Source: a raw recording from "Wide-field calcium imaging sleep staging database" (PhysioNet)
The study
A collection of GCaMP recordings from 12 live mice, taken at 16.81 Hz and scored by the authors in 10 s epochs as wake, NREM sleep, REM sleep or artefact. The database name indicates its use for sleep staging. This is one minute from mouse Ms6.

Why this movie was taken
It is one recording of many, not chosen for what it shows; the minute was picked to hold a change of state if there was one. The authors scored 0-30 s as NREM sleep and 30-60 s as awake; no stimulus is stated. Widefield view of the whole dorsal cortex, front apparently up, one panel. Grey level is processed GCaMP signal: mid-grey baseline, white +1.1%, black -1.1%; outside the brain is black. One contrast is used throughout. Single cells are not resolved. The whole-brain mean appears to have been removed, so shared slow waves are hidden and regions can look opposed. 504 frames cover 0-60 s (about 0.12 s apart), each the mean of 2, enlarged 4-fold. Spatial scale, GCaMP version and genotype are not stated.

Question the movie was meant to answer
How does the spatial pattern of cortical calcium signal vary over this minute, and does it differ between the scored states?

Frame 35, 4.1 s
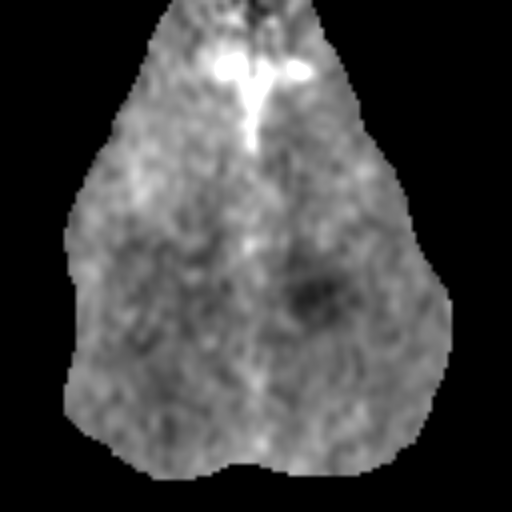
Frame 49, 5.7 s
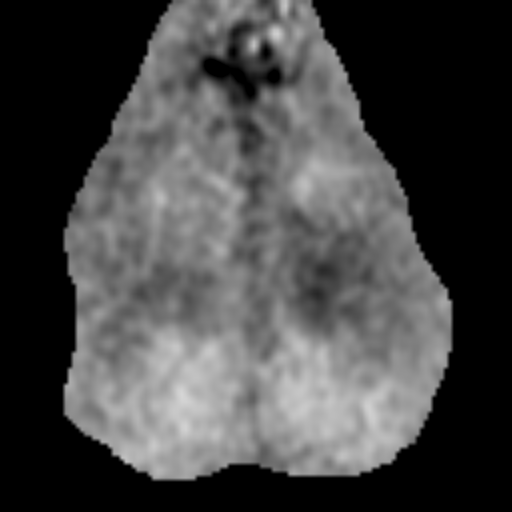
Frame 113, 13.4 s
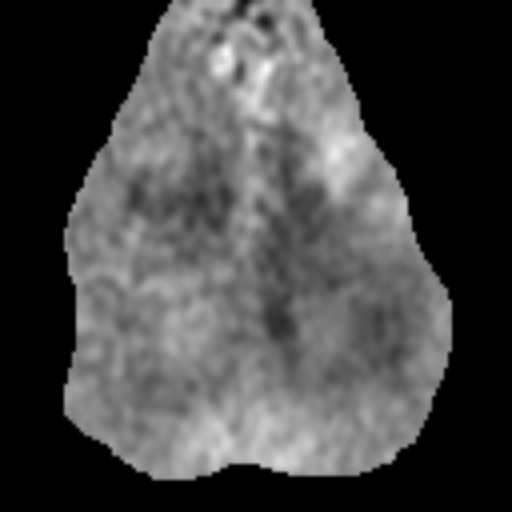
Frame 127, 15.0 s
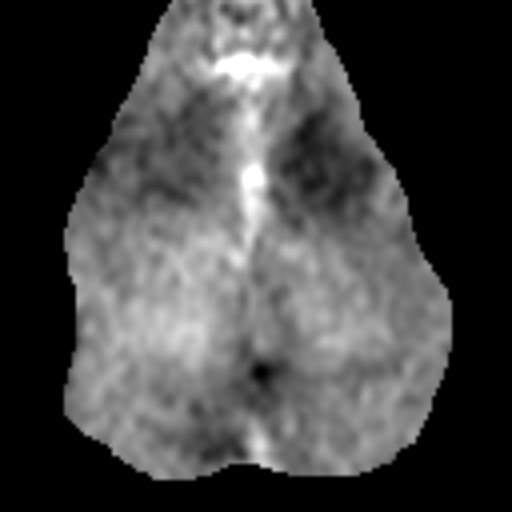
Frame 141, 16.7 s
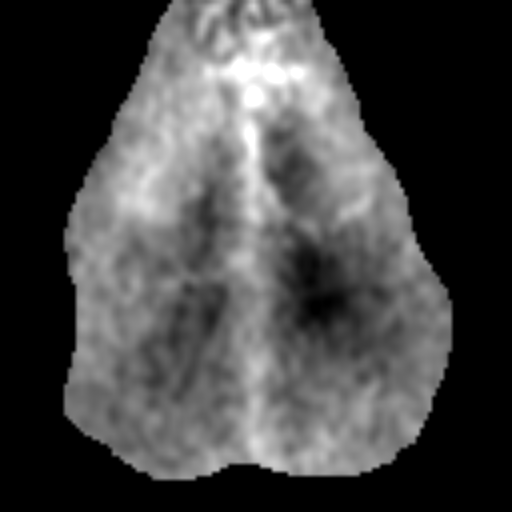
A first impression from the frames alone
The sinus may carry an inverted copy of the removed whole-brain signal. Seen: in many sampled frames a positive sinus goes with low medial or frontal cortex (3.3, 13.6, 15.0, 16.7, 17.1, 47.8, 53.0, 59.2 s), and a negative sinus goes with broad posterior or parietal highs (5.7, 19.1, 22.2, 46.2, 58.1 s). There are exceptions (8.5 and 11.9 s), and the two tributary arms have opposite signs at 54.6 s. Inference: tissue with little GCaMP would turn negative when a positive global mean is subtracted and positive when the mean falls. The sinus could then hint at the shared slow waves this movie hides. The earlier notes treated it only as movement or blood volume, and those remain strong rivals.

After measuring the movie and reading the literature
Vein opposes cortex; hidden-signal copy not supported
The large midline vein brightens when much of the rear cortex darkens, but mean removal forces much of that opposition, and in three movies of one mouse the vein lacked the extra sleep slow-wave power seen in cortex; whether blood or movement drives it could not be tested.

The deciding tests cannot be run: the removed mean, reflectance channel and registration shifts are absent. What can be tested counts against the inverted-copy idea without excluding it.

The rostral sagittal sinus and its arms are the most variable structure here, and they oppose parietal and posterior cortex. Parietal cortex is low in 80% of 92 bright-sinus frames and high in 78% of 86 dark-sinus frames. Frontal cortex shows no reliable zero-lag relation (r -0.13), despite several striking frames. Opposite arms occur in about 3 of 504 frames.

Mean removal alone could have produced much of this. Once each frame averages to zero, every region must oppose the rest. Strips of the same shape elsewhere on the cortex give r -0.85 on average, the sinus -0.91. With the sinus zone shifted in time and each frame re-zeroed, r is still -0.63. Yet the real value, -0.84, exceeds all 33 shifted versions, as it does in 3 of 4 movies of this mouse, so a true relation remains.

If that were a copy of shared activity, I would expect sleep slow waves in the sinus. Over nine NREM and nine wake epochs from three movies of one mouse, cortical patches have 1.59 and 1.49 times more power in NREM (0.5-1.5 and 1.5-4 Hz). The rostral sinus has 0.81 and 1.08. The difference between sinus and cortex is clear in the lower band (p 0.010) and marginal in the upper (p 0.052). Injected signals of about cortical size (0.10% and 0.05-0.07%) would usually have been detected; weaker leaks, or ones below 0.5 Hz, would not.

Timing is mixed. Frontal cortex opposes the rostral sinus best about one second earlier in 4 of 4 movies of this mouse, the order expected if blood follows activity. But parietal cortex is opposed at zero lag, posterior cortex later, the sinus-minus-flank contrast gives shorter leads, and the lead was not clear in the other two mice. The vessel outline and concentration below 0.5 Hz favour blood; isolated jumps and partial flank asymmetry in two movies leave movement open. The vascular cause is inferred, not shown.

Opposition recurs in 5 of 5 other movies, including two other mice. The nearest paper opened, PMC4923135, already describes forced negative correlations from global-signal removal and delayed signal in the sagittal sinus; PMC12119086 describes vessel-driven false fluorescence. Little is left as new. I judge the finding mainly an artefact of processing acting on a vein signal, with about a one in ten chance of an infraslow inverted trace.

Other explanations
1. Inverted copy of the removed mean (about 12%). For: rostral sinus mostly one-signed; parietal opposition at zero lag; opposition beyond the time-shift surrogate in 3 of 4 Ms6 movies; a broad frontal-positive, rear-negative link to the sinus persists above 0.5 Hz. Against: over 9 NREM and 9 wake epochs of 3 Ms6 movies, mean cortical-patch power is higher in NREM (N/W 1.59, p 0.006 at 0.5-1.5 Hz; 1.49, p 0.005 at 1.5-4 Hz), while the T gives 0.81 (95% CI 0.58-1.11) and 1.08 (0.87-1.35) and the midline sinus 0.73 (0.50-1.04) and 0.96 (0.75-1.23). The sinus-cortex difference is clear at 0.5-1.5 Hz (p 0.010, 0.008) and only marginal at 1.5-4 Hz (p 0.052, 0.077). Injected NREM signals are detected with power 0.7-0.8 from SD 0.10% (0.5-1.5 Hz) and 0.05-0.07% (1.5-4 Hz); weaker leaks would be missed. The rim does not copy the sinus (median r 0.02, -0.01, 0.20 in main, fc10, fc6), but fc2 does (0.44), as does the front of the field (r 0.33-0.70), and its indicator level is unknown. Method of mean removal is not stated.

2. Brain movement, perhaps a substantial part. For: jumps at frames 126 and 361, bright-dark bar at frame 72, opposite arms at 459; flank difference r -0.34 and -0.32 in fc10 and fc6. Against as sole cause: one-signed first component; flank difference r -0.01 in main; up-minus-down r -0.05, 0.23, 0.18. Focus shifts untested.

3. Front-to-back travelling cortical wave (about 10%). For: lag gradient from -1.2 s frontally to +0.5 s posteriorly; positive parietal-frontal peaks at -1.4 to -1.7 s. Against: with parietal or posterior seeds the negative peak stays at 0-0.24 s.

4. Clipping (about 0.3% of pixels) trims sinus peaks but cannot create the relation.

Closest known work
Nearest: PMC4923135 (opened, passages), human fMRI. It states that regressing out the global signal forces mean seed correlations to zero or below, creating spurious negatives, and that allowing for delay explains more variance in vessels such as the superior sagittal sinus. Same: the arithmetic and a vein with its own timing. Differs: species, BOLD, seconds-long delays. Left as new here: only the direct comparison of sinus and cortex power in one mouse, a negative result.

PMC12119086 (opened): mouse GFP controls; vessel changes mimic activity signals, and the sagittal sinus is suspected of contributing strongly near cingulate cortex. Differs: no mean removal.

PMC7758068 (opened, passages): larger blood volume and low-frequency oscillation in NREM mouse cortex; no sinus analysis in the passages read.

PMC6284571 (opened, passages): large-vessel signal used as a measure of non-neuronal noise; no inverted-copy claim.

PMC3709423 (not opened; abstract): global regression introduces negative values.

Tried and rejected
Opposition as evidence by itself: rejected, relocated strips give similar values. Arithmetic alone: rejected, real values exceed all 33 time-shift surrogates in 3 of 4 Ms6 movies. Rigid sideways movement as sole cause: rejected for the main movie. Extra NREM slow-wave power in the sinus: not found in 3 movies, with cortex as positive control and an injection test of sensitivity. Low-signal rim as a second copy: absent in 3 of 4 Ms6 movies. Clean 1 s vascular delay: only partly upheld. Repeated frames: none. fc2 (REM, slow drift) was left out of the NREM/wake comparison; Ms4 was not included in it either.

